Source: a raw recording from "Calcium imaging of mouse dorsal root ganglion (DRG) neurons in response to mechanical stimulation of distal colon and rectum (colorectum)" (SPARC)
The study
The authors keep the DRG connected to the colorectum ex vivo, stimulate the colorectum mechanically (distension, mucosal shear) and then chemically (acidic hypertonic solution, inflammatory soup), and image sensory neurons in whole ganglia from T12 to S1 to learn which respond and where they lie.

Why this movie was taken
It is one of many recordings made to survey colorectal afferents. It shows the T13 DRG of mouse 20200124 (female, 14.8 weeks, saline group). The file name indicates mucosal shear, fluid flow along the colorectal lining; "lyr2" probably means a focal layer. VGLUT2 neurons express GCaMP6f (brighter when calcium rises); only a small share of a ganglion's neurons serve the colon. Top: widefield fluorescence, reduced in size. Bottom: the same field aligned, showing local rise over baseline relative to surroundings (black none, white 5%), lightly smoothed; it hides field-wide changes, and focus shifts, movement, debris or dust can also light up. 175 frames, 0 to 34.8 s, one kept in 12 of 2100, so brief events may be missed. Stimulus onset and scale are not recorded.

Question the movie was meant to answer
Do any neurons in this ganglion change their calcium signal during mucosal shear, and if so which, when and for how long?

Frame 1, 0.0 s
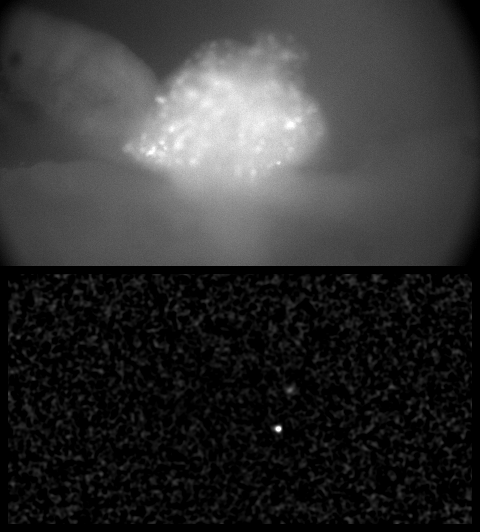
The T13 dorsal root ganglion holds the cell bodies of pseudounipolar sensory neurons, each with one axon branch running to the periphery and another to the spinal cord. Colonic afferents with somata at this level are known to travel in the splanchnic nerves; that pathway carries mucosal afferents, normally silent at rest, but is reported to lack muscular-mucosal ones (PMC6288476). Fluid shear should deform endings in or near the mucosa and open mechanosensitive channels. If spikes reach the soma, voltage-gated channels let calcium in and GCaMP6f brightens; in DRG somata its transients separate single spikes up to about 4 Hz and fuse by 8 Hz (PMC6513768), and the sparse sampling here blurs them further. The test is which of these VGLUT2 neurons, few of them colonic, respond to shear.

The ganglion is mostly quiet now. Many somata glow in the raw view, but that resting brightness reflects indicator level, resting calcium and depth of focus, not firing. Only two places stand above baseline: a compact spot at the ganglion's lower margin, matching a small bright body in the raw view, and a fainter patch over a bright cell or cluster nearby. The first is probably a small neuron with already raised calcium, from spontaneous firing, injury-related discharge or shear that had already begun. Stimulus onset is unknown, and one frame cannot exclude a focus shift or debris, so its time course must decide; the fainter patch is less certain still.

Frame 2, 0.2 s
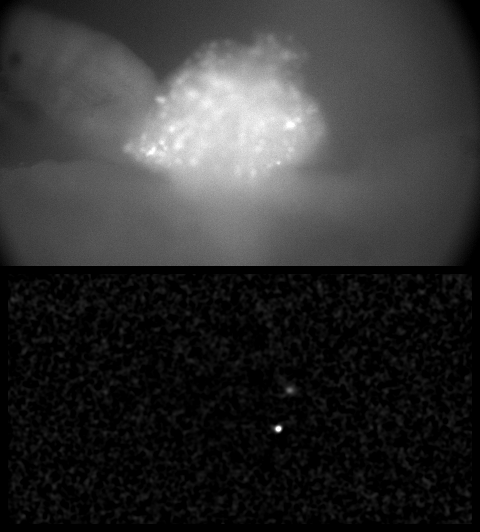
The ganglion stays in the same state: no further neuron rises above baseline, and the two candidates hold their positions. The cell at the lower margin still reads at the top of the local-rise scale, so its calcium is probably still raised; the raw view, where this cell is not clipped, shows no change either. One fifth of a second is short compared with GCaMP6f decay in a soma, so this persistence does not require continued spiking; calcium left from an earlier burst would look the same.

The fainter signal over the neighbouring bright cell or cluster returns in the same place and is a little more compact, while the surrounding speckle has changed. That makes random noise unlikely and a weakly active neuron, or one out of focus, more plausible. A small focus offset on such a bright body remains possible. Nothing yet ties either signal to shear.

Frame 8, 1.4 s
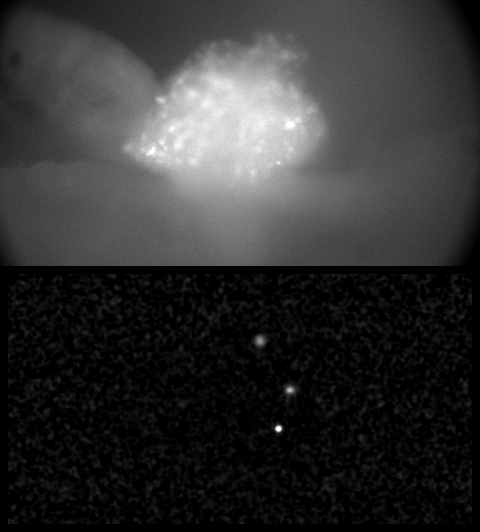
A third neuron probably begins firing. A round, soma-sized signal appears in the upper part of the ganglion at about 1.0 s, where nothing stood above background at 0.8 s, and it is still climbing at 1.4 s. One spike would bring GCaMP6f to its peak well within 0.2 s, so this slower climb suggests calcium adding up over several spikes. Its soft outline probably means a soma deeper than the focal plane.

The signal over the bright cell or cluster has also strengthened, gradually and from before the new neuron appeared. That favours rising calcium over a fixed focus offset, though slow drift could mimic it. The lower-margin cell stays at the top of the scale. After more than a second, leftover calcium from one brief burst is less likely; continued firing or a non-calcium offset fits better.

The staggered timing could reflect shear reaching different endings, or independent spontaneous firing. With stimulus onset unknown, neither can be chosen.

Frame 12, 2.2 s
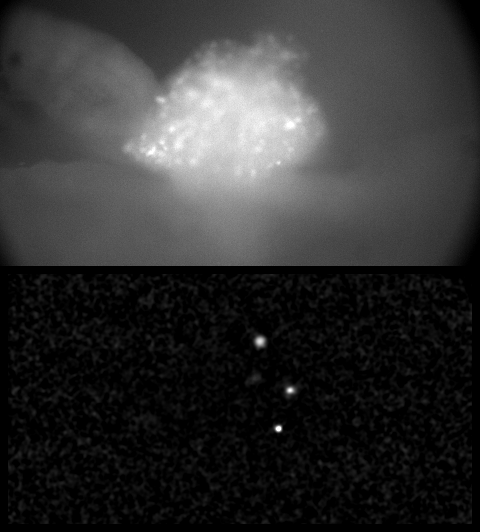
The upper neuron probably keeps firing: its GCaMP6f signal climbs until about 2.0 s, then nearly levels off. That is what a steady spike train would produce, as calcium entering with each spike comes into balance with removal by membrane pumps, the endoplasmic reticulum and mitochondria. A rise lasting about a second does not fit a single spike, though slow release from internal stores could contribute.

The bright cell or cluster also gains signal steadily. Drift in focus should disturb many of the ganglion's other bright somata too, yet they stay at background, so a calcium rise in this cell is now the better reading. The lower-margin cell remains at the scale's ceiling and says nothing new.

A faint, diffuse patch emerges between the upper neuron and the bright cell at 2.0 s and is clearer at 2.2 s. It may be a fourth, deeper neuron starting to respond, but it barely exceeds the speckle. Activity building in several cells would suit a shared shear input, without proving one.

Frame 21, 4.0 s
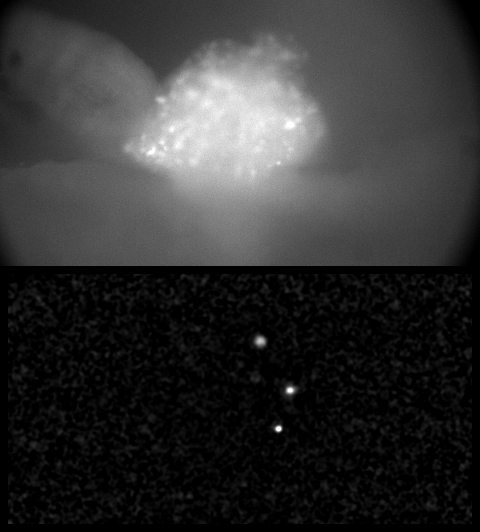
The bright cell or cluster probably fires in bouts: its GCaMP6f signal falls to a low near 2.8 s, then climbs past its earlier level to the scale's ceiling by 4.0 s. Pumps and internal stores would clear calcium during a lull, and renewed spiking would add it back. The upper neuron, which peaks near 2.6 s, does not share this dip and rebound, which argues further against a focus shift. If the signal comes from a cluster, two neighbouring neurons could be taking turns.

The upper neuron stays raised but dims slightly by 4.0 s. Its firing is probably slowing, as in an adapting mechanoreceptor, although fading spontaneous discharge would look similar. These opposite trends weaken the idea of a simple, synchronous shear drive, but endings with different adaptation could still share one stimulus.

The possible fourth neuron dims by 2.8 s, reaches a low near 3.4 s and is rising again at 4.0 s. In the raw view its brightness never falls back to where it stood before 1.4 s, so weak firing through this interval is now the better reading, with calcium rising and easing between small bouts. The lower-margin cell is at the local scale's ceiling but not clipped in the raw view, where it is almost steady, so its firing is probably sustained.

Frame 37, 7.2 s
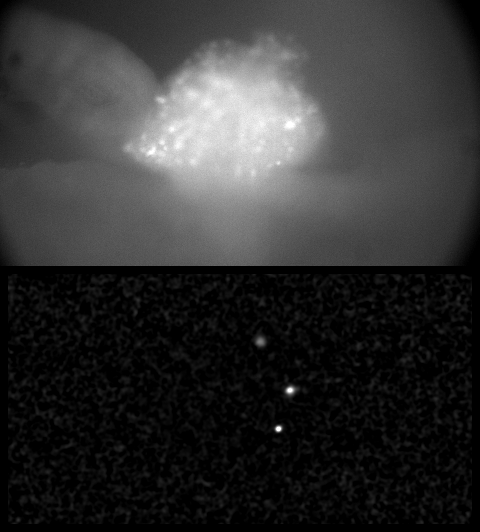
The fourth neuron, between the upper neuron and the bright cell, fires its strongest burst so far. Its GCaMP6f signal peaks near 4.2 s, eases by 5.0 s without returning to its starting level, peaks higher and soma-sized at 5.6 s, then fades until it is lost in the local speckle by 7.2 s. The raw view keeps a small residue there. Renewed spiking on top of incompletely cleared calcium, followed by a slow decline, would produce this. Three peaks at one place since 2.0 s make a real neuron much more likely than noise.

The upper neuron also rises and falls in steps, with peaks near 4.4 and 5.8 s, and reaches its dimmest since its rise near 7.0 s. This decline is slower than GCaMP6f decay alone, so its firing is probably tapering off in bouts. The bright cell stays near the ceiling, and the lower-margin cell declines only slightly in the raw view.

The upper and fourth neurons began within about a second of each other and have peaked within about 0.4 s of each other three times. Light spreading from the upper cell is unlikely, since other places equally far from it show no such rise. A shared input, such as pulsatile flow, could produce this overlap, but with so few peaks chance and irregular spontaneous discharge remain possible.

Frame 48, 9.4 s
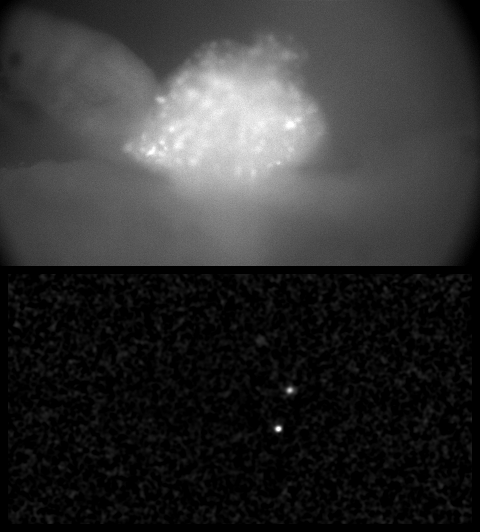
The upper neuron probably stops firing, or nearly so. Its GCaMP6f signal makes two small recoveries, near 7.6 and 8.4 s, then falls until it is barely above background at 9.4 s. Most of the loss takes less than a second, close to what calcium clearance and indicator decay alone would give once spikes cease. The earlier taper therefore looks less like one smooth decline than a period of weaker firing with a final cutoff. In all, this neuron stayed raised for about eight seconds.

The bright cell or cluster also dims after 8.6 s but remains clearly raised, so its firing has probably slowed or paused, as it did near 2.8 s. The fourth neuron keeps only a faint, fading residue. The lower-margin cell still reads at or near the local ceiling, but its raw brightness has slipped by roughly a tenth of its rise or a little more since the start, so its discharge may be easing too.

Three neurons that were raised together from about 2 s are thus winding down within a few seconds of one another. That could mean a shared shear input weakened. It could equally be chance, since the upper and bright cells moved in opposite directions earlier. A focus change seems unlikely with the other somata at background.

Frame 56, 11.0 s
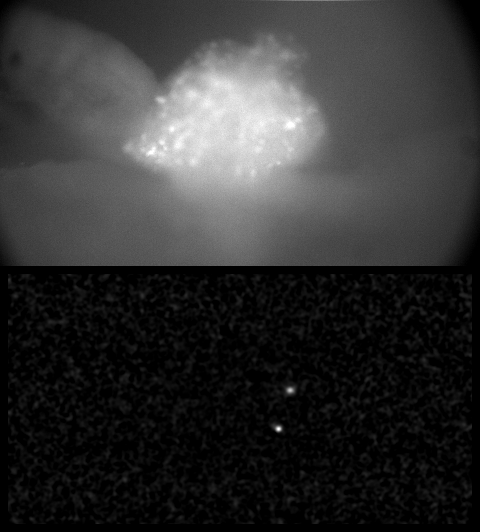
The upper neuron has now fallen silent: its GCaMP6f signal, barely visible at 9.4 s, is lost in the background by 10.0 s and does not return. This completes the decay expected once spiking stops and supports a real cutoff of firing.

The bright cell or cluster does not follow it down. It dims a little further, to a low near 10.2 s, then recovers slightly, peaking near 10.8 s. Calcium left over from earlier spikes should have fallen much further by now, so slow firing probably continues. This weakens the idea that both cells lost a common shear drive.

The lower-margin neuron starts to lose calcium faster: in the raw view, where it is not clipped, its slow decline steepens after about 10.2 s, so its spiking has probably slowed. As its core dims, a faint lobe appears on one side by about 10.6 s and persists at 11.0 s. The lobe rises slightly in the raw view while the core falls, which a simple dimming or focus change of one body would not produce. An adjoining neuron may be firing briefly, but the two lie too close together to count it as a separate responder.

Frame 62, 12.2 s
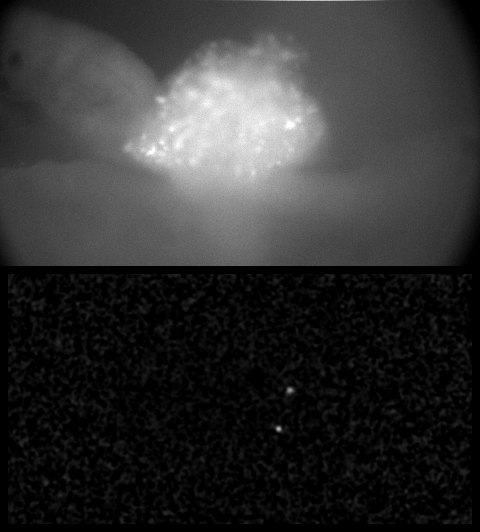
The lower-margin cell's calcium falls to its lowest level so far. Its GCaMP6f signal leaves the local scale's ceiling soon after 11.0 s and reaches a moderate level by 12.2 s, and the small body also dims in the raw view. The raw view never clips this cell, so the whole fall can be followed: it began near 10.2 s and removed roughly a third of the signal in two seconds. That is slower and less complete than clearance alone should give, so its spiking has probably slowed rather than stopped, letting pumps and internal stores gain on calcium entry. This change argues against a fixed offset or static debris, though a small focus shift could still dim it.

The lobe beside it fades by about 11.6 s, after roughly a second. A brief burst in an adjoining neuron would look like this, but it overlaps the main cell too closely to be sure.

The bright cell or cluster declines only slightly, too slowly for simple clearance, which suits weak, tapering discharge. The upper and fourth neurons stay silent. Activity is thus waning in both remaining cells, as adaptation, weakening shear or fading spontaneous firing could all produce.

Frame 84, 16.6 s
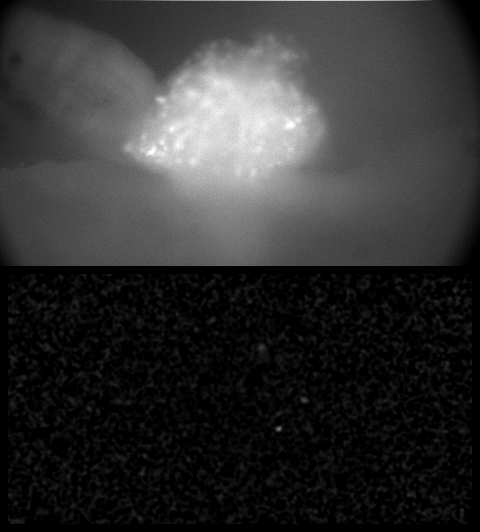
The lower-margin neuron probably resumes firing. Its GCaMP6f signal rebounds to the ceiling by 13.6 s, stays near it to about 15.2 s, then falls to a dim remnant by 16.6 s; the raw view, not clipped here, shows the same second rise and fall. Renewed spiking followed by calcium clearance would produce it, and it further weakens a static-debris explanation.

The bright cell or cluster goes the other way, fading until it is barely above background by about 15.8 s. This takes over three seconds, slower than indicator decay alone, so its discharge probably tapered off.

A fifth neuron probably starts to fire just beside it, toward the ganglion's outer edge. It peaks at 14.4 s, is lost by about 15.6 s, peaks higher in the same place at 16.2 s and is already fading at 16.6 s, as two brief bursts would do.

A faint, diffuse signal also emerges in the upper ganglion from about 16.2 s. Its centre lies roughly two thirds of a soma's width from the upper neuron, on the side toward the fourth, so it may be a separate deep cell rather than the upper neuron restarting. Such unsynchronized bouts favour irregular ongoing discharge, without excluding shear.

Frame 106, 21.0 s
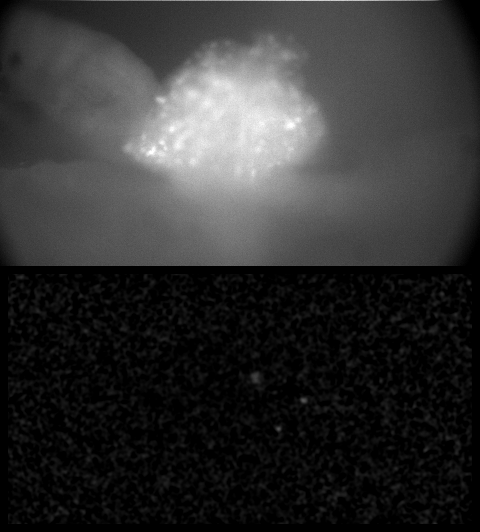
The fifth neuron, just outside the bright cell, is probably firing in real bursts. Its GCaMP6f signal is lost by 17.4 s, returns in the same place by 18.8 s, then climbs in three steps, with peaks near 18.8, 19.6 and 20.4 s, and falls sharply by 21.0 s. Each step begins before the last has cleared, so calcium adds up across short spike bursts about 0.8 s apart, and the final fall is about what clearance would give once they stop.

The lower-margin neuron also has a smaller bout, peaking near 19.4 s. This partial overlap could reflect a shared shear input or chance.

The diffuse signal beside the upper neuron strengthens to about 17.4 s and is mostly gone by 18.8 s. A separate patch below it shows from about 17.8 s while the first is still visible, so two deep cells are probably involved. This patch lies exactly where the fourth neuron was, so that neuron probably fires again; it peaks near 18.0 s, nearly vanishes, then rebuilds from 20.2 to 21.0 s. The bright cell stays silent. Activity moves between cells without a common onset, still favouring irregular discharge.

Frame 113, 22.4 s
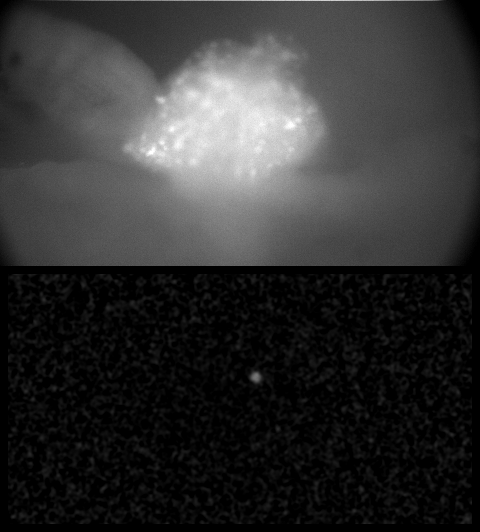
The deep neuron in the central ganglion, probably the fourth one, enters its strongest bout in this movie so far. Its GCaMP6f signal, building since 20.2 s, keeps climbing to about 22.0 s and then levels off, while a patchy outline resolves into a round, soma-sized body. A two-second climb needs repeated calcium entry, so sustained spiking is more likely than the brief burst seen near 5.6 s, with the plateau marking a balance between entry and removal. Slow release from internal stores could add to it.

The other two active cells fall quiet. The fifth neuron is lost by 22.0 s, about as expected from clearance after its last spikes. The lower-margin neuron brightens slightly to 21.4 s, then fades to a trace by 22.4 s, so a small late burst probably preceded its pause.

One cell rising while two decay argues against a shared focus shift or one synchronous drive. Shear reaching different endings in turn remains possible.

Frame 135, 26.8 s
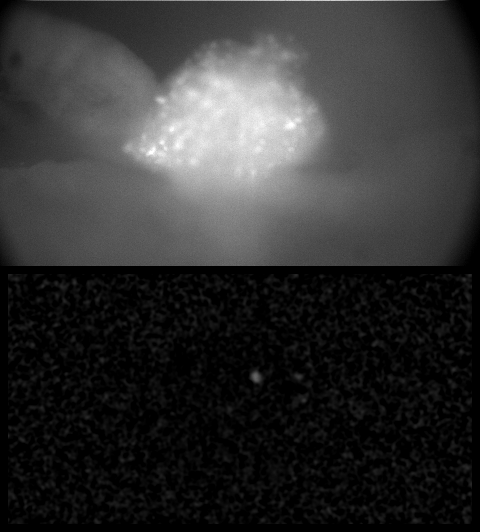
The central deep neuron, the fourth, keeps firing: its GCaMP6f signal peaks near 22.8 s, eases to a dip at 26.0 s, about 40% below that peak, and recovers slightly by 26.8 s. Raised calcium for more than six seconds needs continuing entry, so its spiking has probably eased rather than stopped.

Just outside the bright cell, the fifth neuron probably bursts twice more in quick succession. Its compact signal is absent at 23.2 s, peaks near 24.0 and again, higher, near 24.8 s, and is almost gone by 26.0 s, as short spike trains followed by clearance would produce. A faint return at the same place near 26.6 s is probably another, weaker burst. The fourth neuron follows none of these peaks, so the two still show no shared drive.

On the bright cell's other side a faint patch has been growing slowly since about 24 s and is clear by 26.8 s. The bright cell itself reads darker than its surroundings, and falling calcium there could make a neighbour look raised through the local comparison, so this patch is only a candidate sixth neuron. The lower-margin and upper neurons stay silent.

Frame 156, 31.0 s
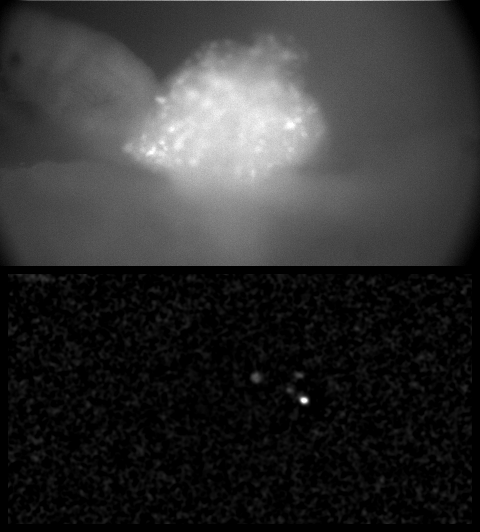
The fifth neuron, flanking the bright cell on the lower-margin side, starts a series of strong bursts. Its GCaMP6f signal jumps from a trace to the ceiling between 27.6 and 28.2 s, drops sharply by 28.8 s, rises to a second peak near 30.0 s, eases and returns to the ceiling by 31.0 s. Clustered spikes separated by short pauses, each followed by partial calcium clearance, would produce this. The signal keeps the same position as in its earlier bursts, so it is probably the same cell firing harder. The patch on the opposite side stays faint and rises only slowly, so it remains unproven.

The bright cell, long silent, probably fires a brief burst: a compact signal appears at its position from about 29.8 s, peaks at 30.4 s and has halved by 31.0 s. The fourth neuron dips by about a third near 28.8 s and then recovers, suggesting continued discharge with a short lull. Its dip coincides with the fall in the fifth neuron's signal, but it does not share the jumps, which argues against tissue movement causing the bursts. Each cell keeps its own timing, favouring irregular firing, though pulsatile flow acting on a few sensitive endings remains possible.

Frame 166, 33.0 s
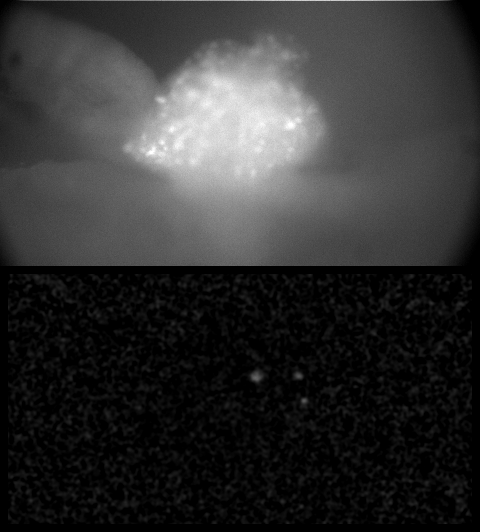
The fifth neuron probably ends its series of bursts. Its GCaMP6f signal stays at the ceiling until about 31.6 s, drops clearly by 32.0 s, then fades more slowly to a dim remnant by 33.0 s. Calcium clearance after the last strong burst would give the early drop, while the slower tail may reflect residual calcium after heavy spiking or a few scattered late spikes.

The bright cell's brief signal decays until it is lost by about 32.0 s, over roughly a second and a half from its peak, as clearance after a short burst would give. The fourth neuron strengthens modestly to a small peak near 32.4 s, so its discharge probably persists with a slight pickup.

The faint patch on the bright cell's other side also persists and becomes more compact. It was visible even while the bright cell was raised, and its own raw brightness has risen, which argues against a local-comparison artefact. Yet it climbs as a slow ramp without distinct bursts, unlike the other cells, so a weakly active sixth neuron and a slow local focus change both remain plausible. These opposing trends still show no common shear-locked response.

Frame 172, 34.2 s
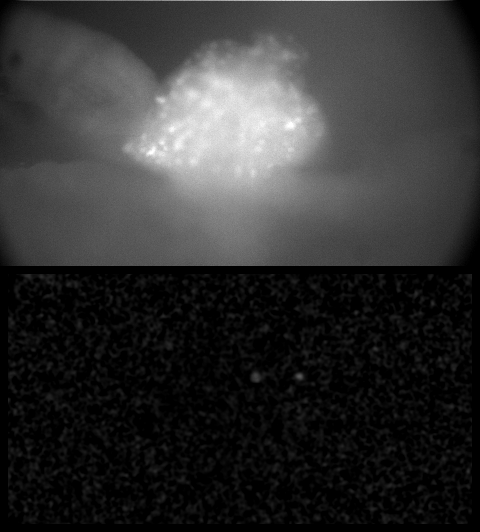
The bright cell probably fires another brief burst. Its GCaMP6f signal is at background at 33.2 s, appears by 33.4 s, peaks at 33.6 s, weakens by 34.0 s and is barely above the speckle at 34.2 s. A rise within about 0.4 s followed by a slower decay fits one or a few spikes followed by clearance, although a small local tissue shift at so bright a body could add to it.

The candidate sixth neuron, on the bright cell's far side from the lower margin, holds its level through the burst and after it. It shows no step of its own, so it is not simply a shadow of the bright cell, but neither does it show the rise and decay that would identify spiking. The fifth neuron, flanking the bright cell, loses its last signal by about 34.2 s, completing the clearance after its bursts. The fourth neuron dims again by 34.0 s, so its pickup was short-lived, but its calcium remains raised after more than ten seconds.

These cells clearly change activity, but their separate timings still favour irregular discharge, and without stimulus onset none can be called shear-responsive.

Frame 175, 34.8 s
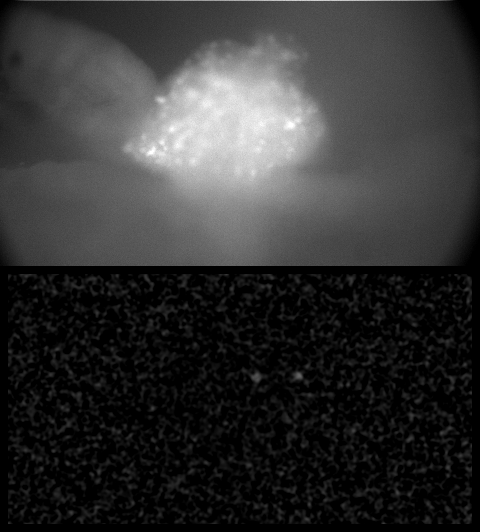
The ganglion ends the recording with the fourth neuron still active, the candidate sixth still raised, and no visible new onset. The fourth neuron's GCaMP6f signal holds or recovers a little; the coarser speckle in the last frame is noise, not new firing. Without further calcium entry it should have dimmed noticeably over 0.6 s, so discharge probably continues. It has now stayed raised for about 14 s, apart from small dips. The sixth's compact signal has grown slowly for about ten seconds without a burst. A slow calcium rise would do this, but so would a slow, local change of focus; movement of the whole ganglion is too small to explain it. The bright cell keeps at most a fading trace, and the fifth, lower-margin and upper neurons are silent.

Over the whole movie, five neurons probably changed their calcium, from bursts of about a second to bouts of many seconds, with a sixth uncertain. Three of them, the upper, fourth and bright cells, were raised together from about 2 to 8 s, which is the nearest thing to a common response, but their later bouts and those of the other two cells kept separate schedules. This looks more like ongoing irregular discharge than one synchronous shear response, but without stimulus timing or a colonic tracer, neither shear sensitivity nor colonic origin can be assigned.

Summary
DRG somata report activity that arrives from peripheral endings or arises in the neuron itself: spikes open calcium channels, GCaMP6f brightens, then pumps and internal stores clear the calcium. Most neurons in this ganglion showed no detectable local change; five probably fired, and a sixth is uncertain. The lower-margin neuron was raised from the start, declined slowly and then faster to 12.2 s, rebounded at about 13.6 to 15.2 s, had a smaller bout near 19.4 s and was silent by about 23 s. The upper neuron rose at about 1.0 s and was silent by 10.0 s; a faint signal near 17 s lay beside it and may be another cell. The bright cell or cluster was raised until about 15.8 s, with brief events near 30.4 and 33.6 s. The fourth neuron was raised from about 2 to 8 s with peaks at 2.2, 4.2 and 5.6 s, returned near 18.0 s, then stayed raised from about 20.2 s to the end. The fifth burst repeatedly from 14.4 to about 32 s. The sixth only crept upward from about 24 s.

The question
The movie answers this partly. Some neurons almost certainly changed their calcium: comparing 0.0, 4.0, 12.2, 26.8 and 34.8 s shows different cells raised at different times. Durations ranged from about a second (the bright cell, 33.6 s) to about nine seconds (the upper neuron) and 14 s (the fourth). The movie cannot show that shear caused any of it. Stimulus onset is unknown and there is no known unstimulated period. The upper, fourth and bright cells overlapped from about 2 to 8 s, the best candidate for a shared drive, but no later onset was shared. Five other recordings of this ganglion argue for ongoing discharge: the fifth neuron bursts irregularly in all of them, and the lower-margin, bright, upper and fourth cells are each active in at least one whose stimulus was probably distension, not shear. These cells are therefore real but not shown to prefer shear. Long bouts also fit poorly with mucosal afferents, described as silent at rest with brief bursts to stroking (PMC6288476). Colonic origin is unknown. The sixth appears in none of the other recordings and is the least certain.

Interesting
1. The active neurons all lie in one half of the ganglion, while the many bright somata at its tapered end showed no clear events. The other recordings of this ganglion, at other focal layers, add a few active cells nearer the middle but little at the tapered end. Neurons with a common target may sit together, though in the L6 ganglion shear-sensitive colorectal somata were spread out (PMC6513768). Confidence is low with so few cells. Colonic retrograde tracing would test it.

2. The bright cell and the fifth neuron were active mostly at different times here, the bright cell early and its neighbour later. In the probable distension recording at the same layer both were raised together for the first several seconds, so the alternation is probably chance. Coupling through satellite glia has been proposed in colonic DRG work (PMC4602093) but is not needed here. Repeated recordings with cross-correlation, then gap-junction block, would test it.

3. The fourth neuron fired in separate small peaks early on, partly in step with the upper neuron, then held a plateau for about 14 s alone. It may change firing mode, or internal stores may prolong its calcium. I am fairly sure of the two time courses, not the cause. Electrical recording during imaging, store depletion, and cutting or silencing the colonic nerve would separate spiking from store release and peripheral from somatic origin.

